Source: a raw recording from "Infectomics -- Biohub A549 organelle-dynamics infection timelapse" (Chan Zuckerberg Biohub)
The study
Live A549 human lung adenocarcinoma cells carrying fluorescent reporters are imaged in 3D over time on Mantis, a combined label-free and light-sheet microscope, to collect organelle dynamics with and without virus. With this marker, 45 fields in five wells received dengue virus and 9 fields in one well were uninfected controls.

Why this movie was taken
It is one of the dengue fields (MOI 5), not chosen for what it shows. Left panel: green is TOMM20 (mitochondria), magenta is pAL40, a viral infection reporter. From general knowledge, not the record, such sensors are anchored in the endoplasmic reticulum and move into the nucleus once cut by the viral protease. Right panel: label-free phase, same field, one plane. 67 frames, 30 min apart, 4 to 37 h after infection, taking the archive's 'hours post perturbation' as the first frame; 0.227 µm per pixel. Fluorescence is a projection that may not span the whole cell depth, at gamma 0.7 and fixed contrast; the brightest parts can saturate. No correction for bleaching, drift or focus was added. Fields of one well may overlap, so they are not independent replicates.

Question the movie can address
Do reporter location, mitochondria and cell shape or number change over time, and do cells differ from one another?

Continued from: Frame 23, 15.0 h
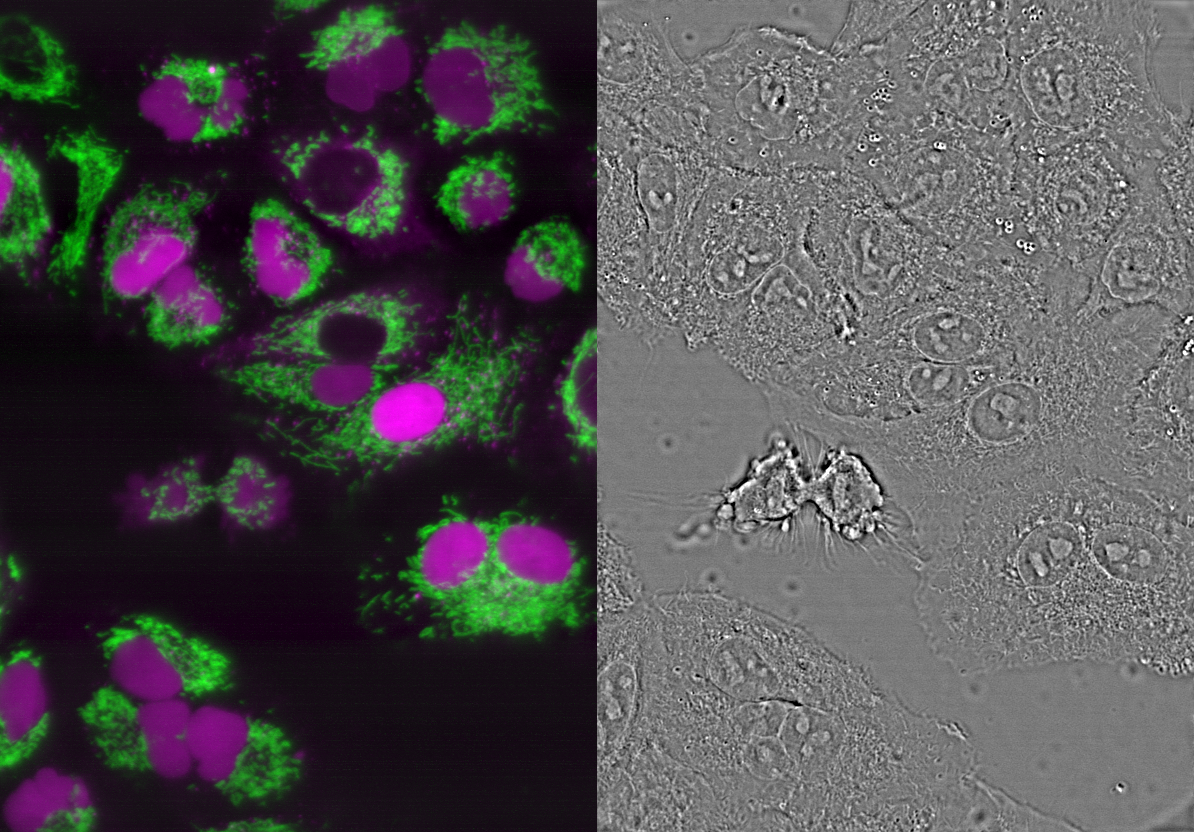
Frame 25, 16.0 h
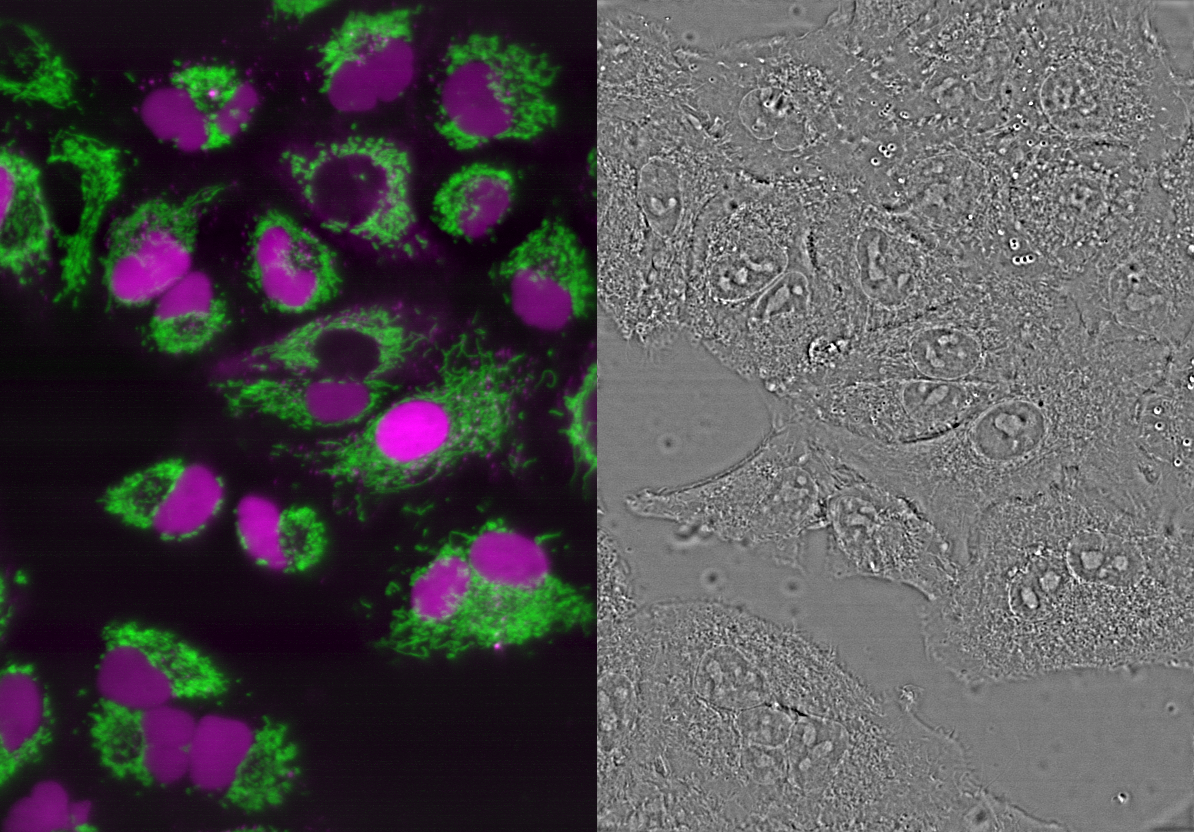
The spindle-shaped cell has finished dividing well enough for both daughters to re-adhere and rebuild their interiors. By 15.5 h the blebbing halves have flattened, and pAL40 has left the cytoplasm and concentrated in each new nucleus. That recovery within 30 minutes supports the earlier reading: the mitotic dimming was mostly dispersal, and nuclear import probably recaptured sensor already cleaved in the mother, so no new protease activity is required.

TOMM20-labelled mitochondria also regather around the nuclei, then by 16.0 h form caps on the outer sides, leaving the sister nuclei facing each other. The presumed daughters at 6 h had the same layout, which strengthens their identification as sisters. The mitochondria-poor centre of each cap may hold the centrosome and Golgi, though neither is labelled.

The binucleate cell's nuclei reposition again without dividing. Beside the brightest nucleus, the moderately labelled one lies within its own lens-shaped phase outline, further evidence of separate cells. One adjoining nucleus stays dark, and the mitochondrial networks remain extended.

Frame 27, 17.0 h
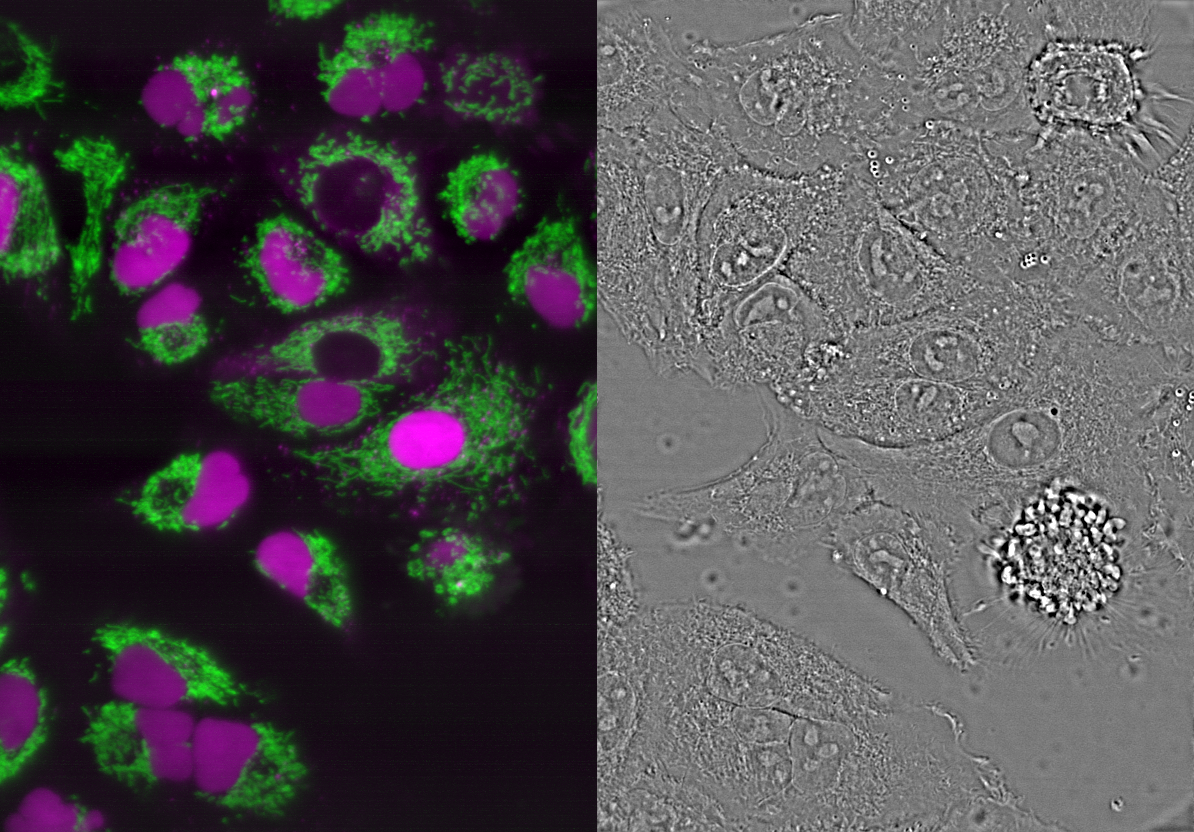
The binucleate cell dies, probably by apoptosis, and is the first clear death among cells reporting probable infection. At 16.0 h it is spread, with two full-sized pAL40-positive nuclei and an extended network. By 16.5 h it has contracted into a ball covered in blebs, its TOMM20 clumped beside one small, dimmer patch of nuclear sensor. By 17.0 h it is still blebbing, and its mitochondria have become rounded, partly ring-like bodies, suggesting swelling or fragmentation. Dengue may have caused this, but its binucleate state could have contributed, and the cell with the brightest nuclear sensor stays spread with its filaments intact. Collapse accompanies death here rather than visibly preceding it.

A cell at the upper-right margin, next to the daughters born at 14 h and not one of them, rounds too but probably enters mitosis: its surface lacks the dense blebs, retraction fibres persist, nuclear pAL40 disperses and mitochondria become short, scattered elements. Division is not yet visible. Meanwhile, the spindle-shaped cell's daughters move apart, both retaining nuclear sensor.

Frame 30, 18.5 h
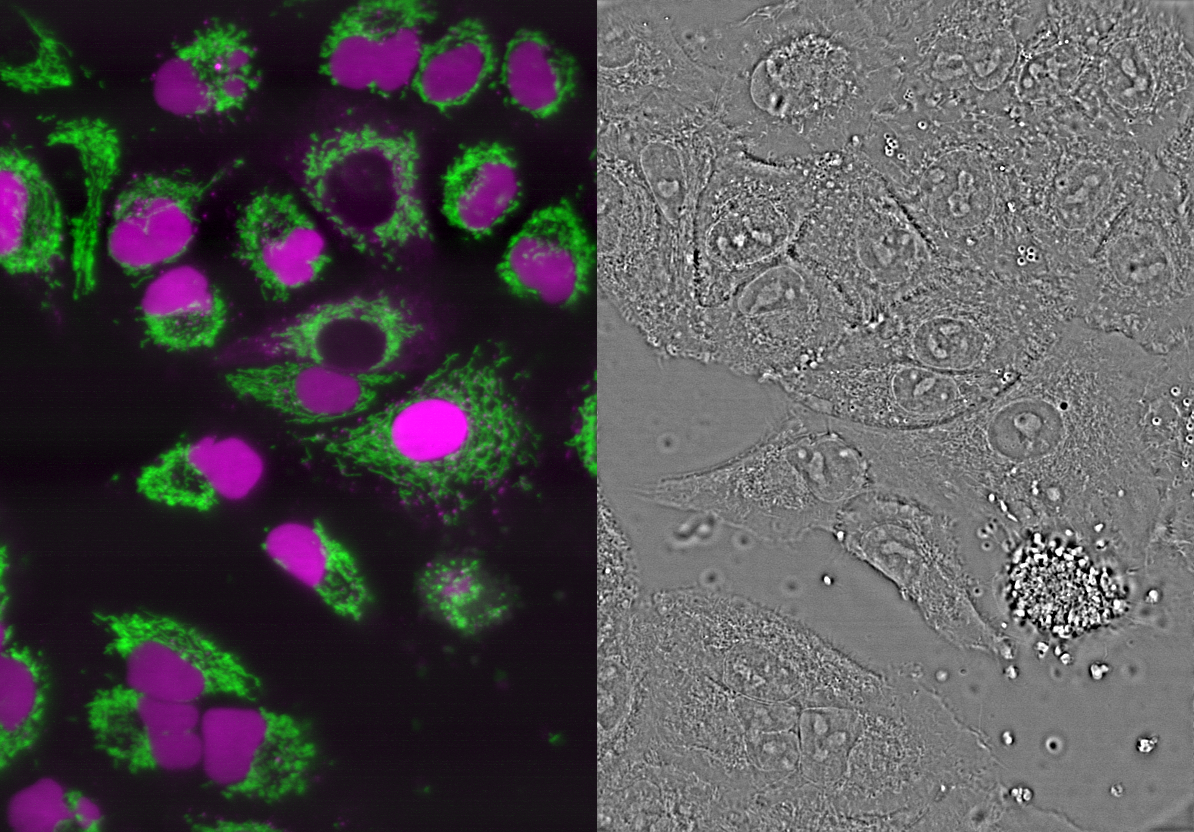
The cell at the upper-right margin completes mitosis, while the binucleate cell breaks apart. By 17.5 h two TOMM20-rich daughters replace the rounded cell, with pAL40 back in both nuclei, and by 18.5 h they have flattened. As in the earlier divisions, this probably reflects re-import of sensor already cleaved.

The dying cell stays blebbed and shrinks. Its nuclear pAL40 forms small patches, then fades, while TOMM20 breaks into dim puncta within a diffuse haze. By 18.5 h fragments lie scattered on the substrate, as expected of shed apoptotic bodies. The haze and fading suggest the cell is becoming leaky, though loss from the imaged depth could contribute. Its neighbours remain spread, so death is not spreading here.

Several sensor-positive nuclei are now notched or lobed, most clearly in a daughter of the 11 h division, where mitochondria fill the indentation. It lies below an upper cell that also has a ring-shaped network around a nearly dark nucleus. Dengue's perinuclear ER factories could press on the nucleus, but crowded organelles or recent mitosis could do the same. The central ring-shaped cell's nucleus stays dark too, and the brightest cell keeps its filaments.

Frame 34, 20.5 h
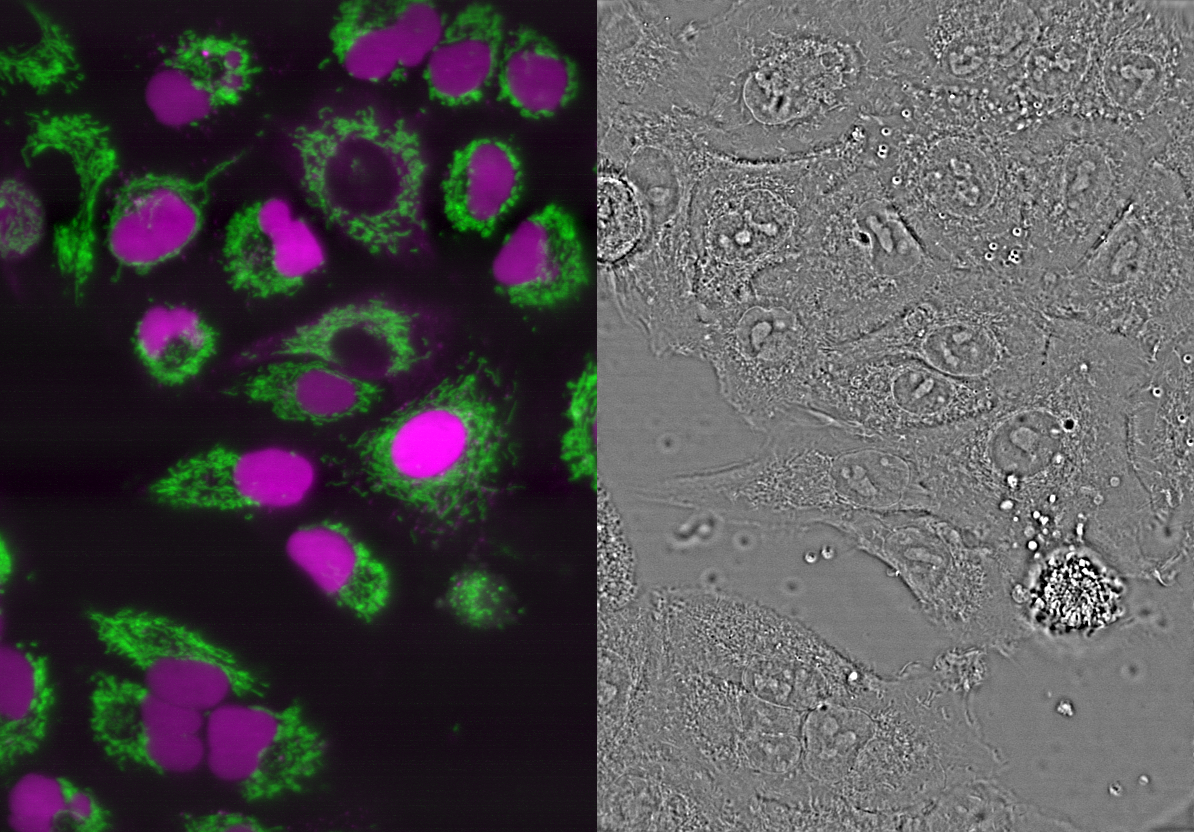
The cell at the left edge is probably entering mitosis, while nuclei elsewhere deform without dividing. Its pAL40 is sharply nuclear through 19.5 h, then mixes with the mitochondria by 20.0 h, as expected when the envelope opens; by 20.5 h the cell is smaller, rounded and bright-rimmed in phase. Division is not yet visible, so early death remains possible.

The notched nucleus below the upper ring-shaped network pinches into two unequal, joined lobes by 19.5 h and stays that way. It retains concentrated sensor, so this is not mitotic envelope breakdown. Mitochondria curve around a sparse zone facing the indentation, so an unlabelled centrosome, Golgi or viral ER factory could be pressing there. By contrast, one daughter of the spindle-shaped cell smooths its notched nucleus, probably recovering from division, so notching alone does not indicate infection.

The corpse compacts and loses its last pAL40 patches, while the brightest cell keeps filaments in a slightly drawn-in network. The nuclei of both ring-shaped cells, upper and central, remain nearly dark.

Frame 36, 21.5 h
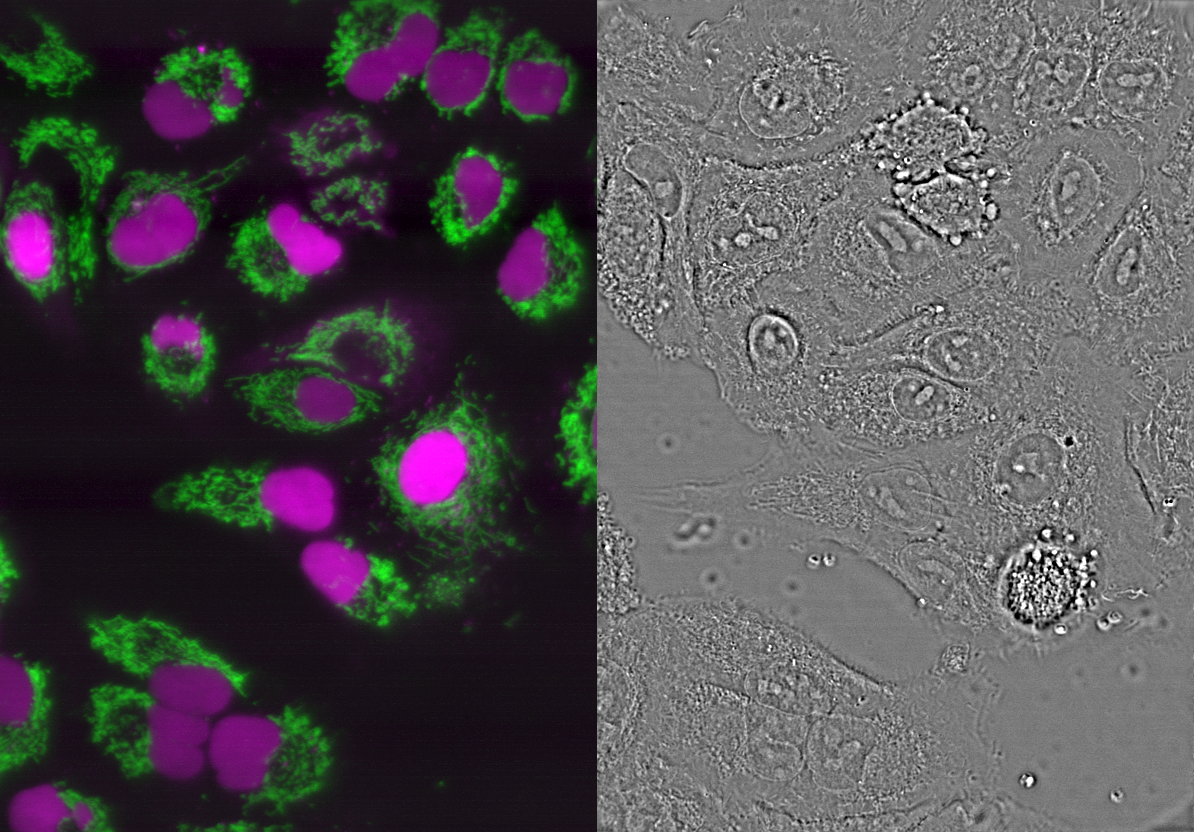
The upper ring-shaped cell, whose nucleus never clearly accumulated pAL40, now divides on much the same schedule as the sensor-positive cells. It is spread at 20.5 h, rounded on retraction fibres by 21.0 h, and split into two blebbing bodies by 21.5 h. At 21.0 h its mitochondria are short elements around a clear central band, probably the chromosomes or spindle. Because they shorten here without evident sensor cleavage, this change belongs to mitosis (in other cells, Drp1-driven fission) rather than infection. Before division its cytoplasm held as much pAL40 as cells that did relocate it, so uninfected, delayed or restricted infection fits better than low expression. The central ring-shaped cell stays in interphase beside the moderately labelled one.

The left-edge cell was exiting mitosis, not dying. It flattens by 21.0 h with sensor still spread through its cytoplasm, then concentrates pAL40 in a compact, bright nucleus by 21.5 h, as re-import predicts. Its sister is probably out of view.

The two-lobed nucleus stays constricted. The corpse loses most remaining TOMM20 signal while persisting in phase, from degradation, leakage or drift out of the imaged depth.

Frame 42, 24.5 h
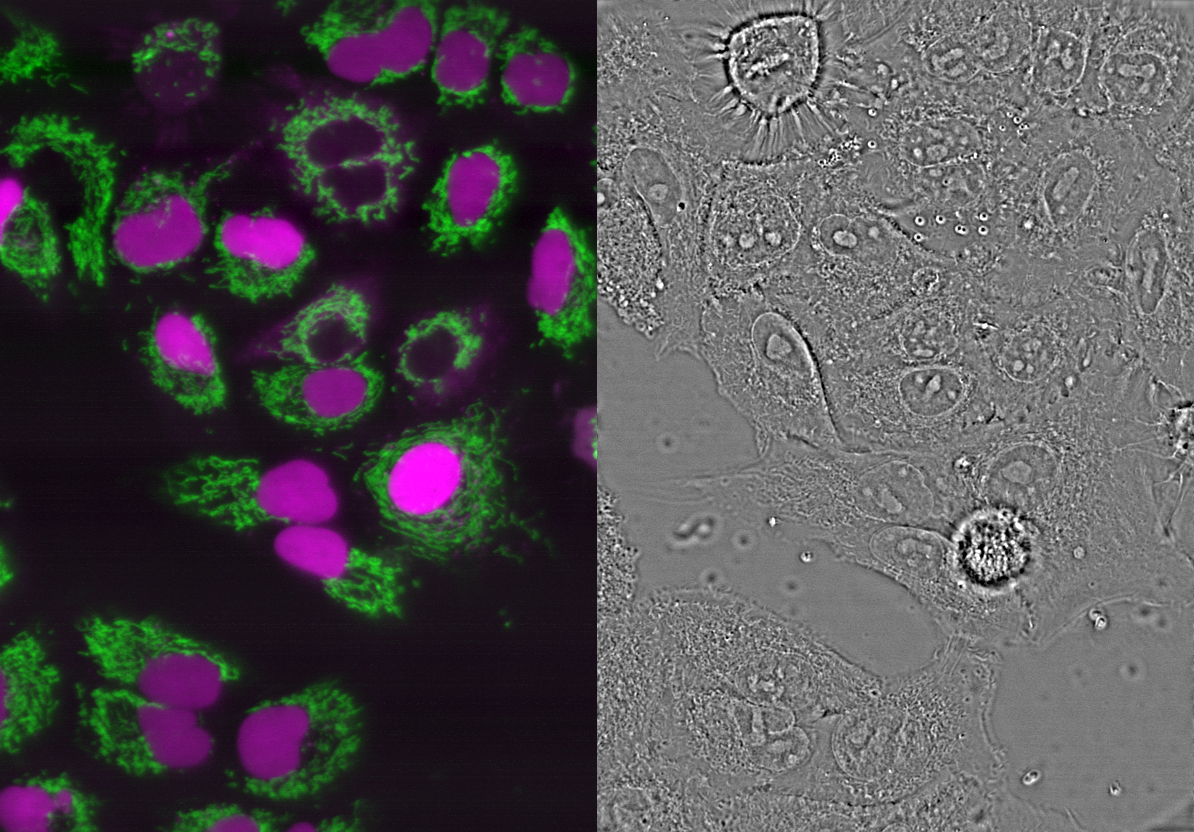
Two cells with dark nuclei have now divided, and all four daughters rebuild without clear nuclear pAL40. The upper ring-shaped cell's daughters have flattened by 22.0 h with mitochondria encircling their nuclei, and are still dark at 24.5 h. The second is the central ring-shaped cell followed from the start, which overlaps the moderately labelled one: it rounds at 23.5 h and is two daughters by 24.0 h. Sensor-positive mothers refilled both nuclei in that time, so these mothers probably carried little cleaved sensor. Both had held cytoplasmic pAL40 comparable to cells that relocated it, so absent, delayed or restricted infection is more likely than low expression. The moderately labelled neighbour stayed in interphase throughout, confirming that this overlapping pair is two cells.

A sensor-positive cell at upper left enters mitosis between 24.0 and 24.5 h: it rounds on retraction fibres, nuclear pAL40 disperses, and a central bar in phase is probably the metaphase plate. The right-edge cell also rounds, but is too cut off to distinguish division from death.

The two-lobed nucleus relaxes into a notched bean by 24.5 h, so its constriction was reversible. The brightest cell keeps its filaments.

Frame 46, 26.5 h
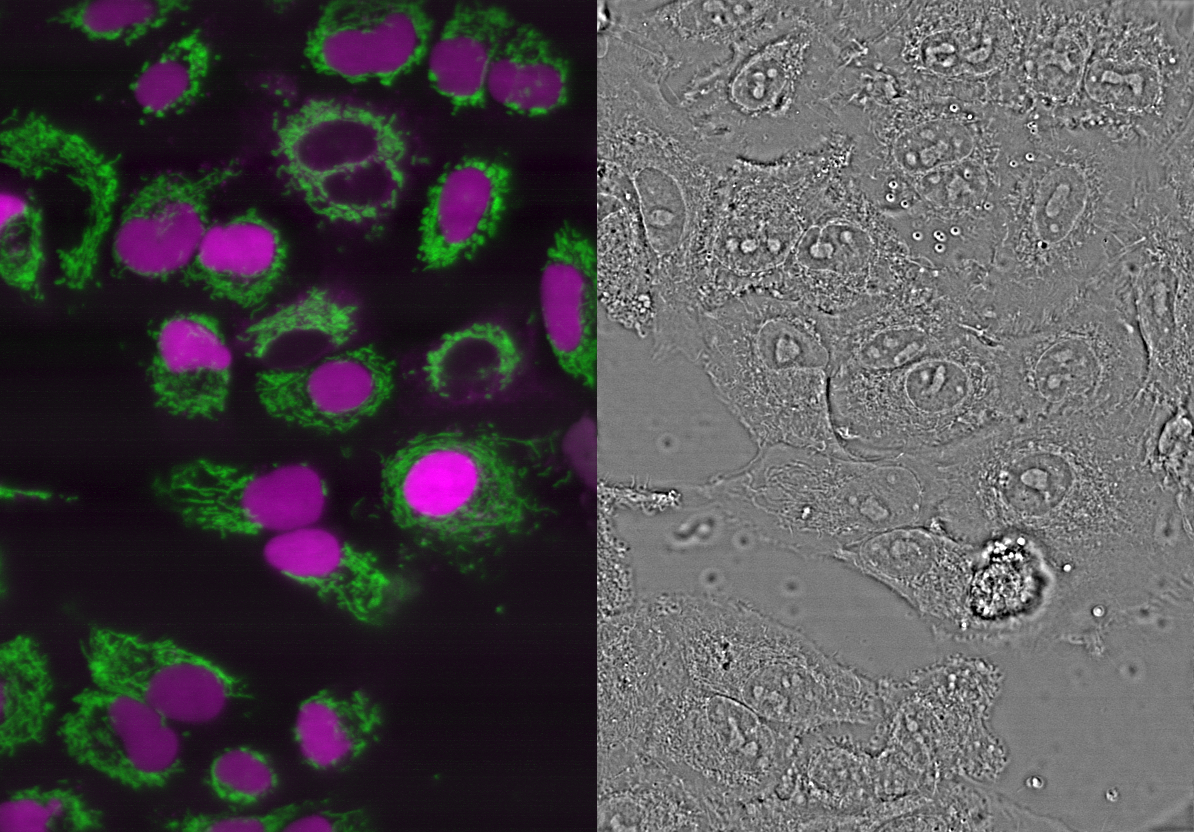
Two more sensor-positive cells divide, so infection reported by pAL40 still does not block the cell cycle some 17 h after the first strong signals appeared nearby. The upper-left cell splits by 25.0 h, confirming that its central bar was a metaphase plate. The lower cell loses its sharp nuclear signal and rounds by 25.0 h, stays rounded at 25.5 h, becomes two bodies by 26.0 h, and is flattened with pAL40 back in both nuclei by 26.5 h. While it is rounded, faint sensor reaches its retraction fibres, supporting a soluble fragment able to diffuse through the cytoplasm.

A left-edge cell with hardly any pAL40 probably dies beside the upper-left division. It is spread with filamentous mitochondria at 24.5 h, contracts at 25.0 h into a ball of blebs with clumped TOMM20, and has vanished by 25.5 h, probably by detaching. With so little reporter its infection status is unknown.

The two dark-nucleus sister pairs gain at most a faint haze, long after the positive daughters refilled, so little cleaved sensor was inherited. The right-edge cell stays compact for over 2 h, longer than the completed mitoses, which makes mitotic delay or early death more likely.

A left-edge neighbour extends a thin, mitochondria-bearing process into the cell-free gap. The brightest cell draws its network in slightly but keeps its filaments.

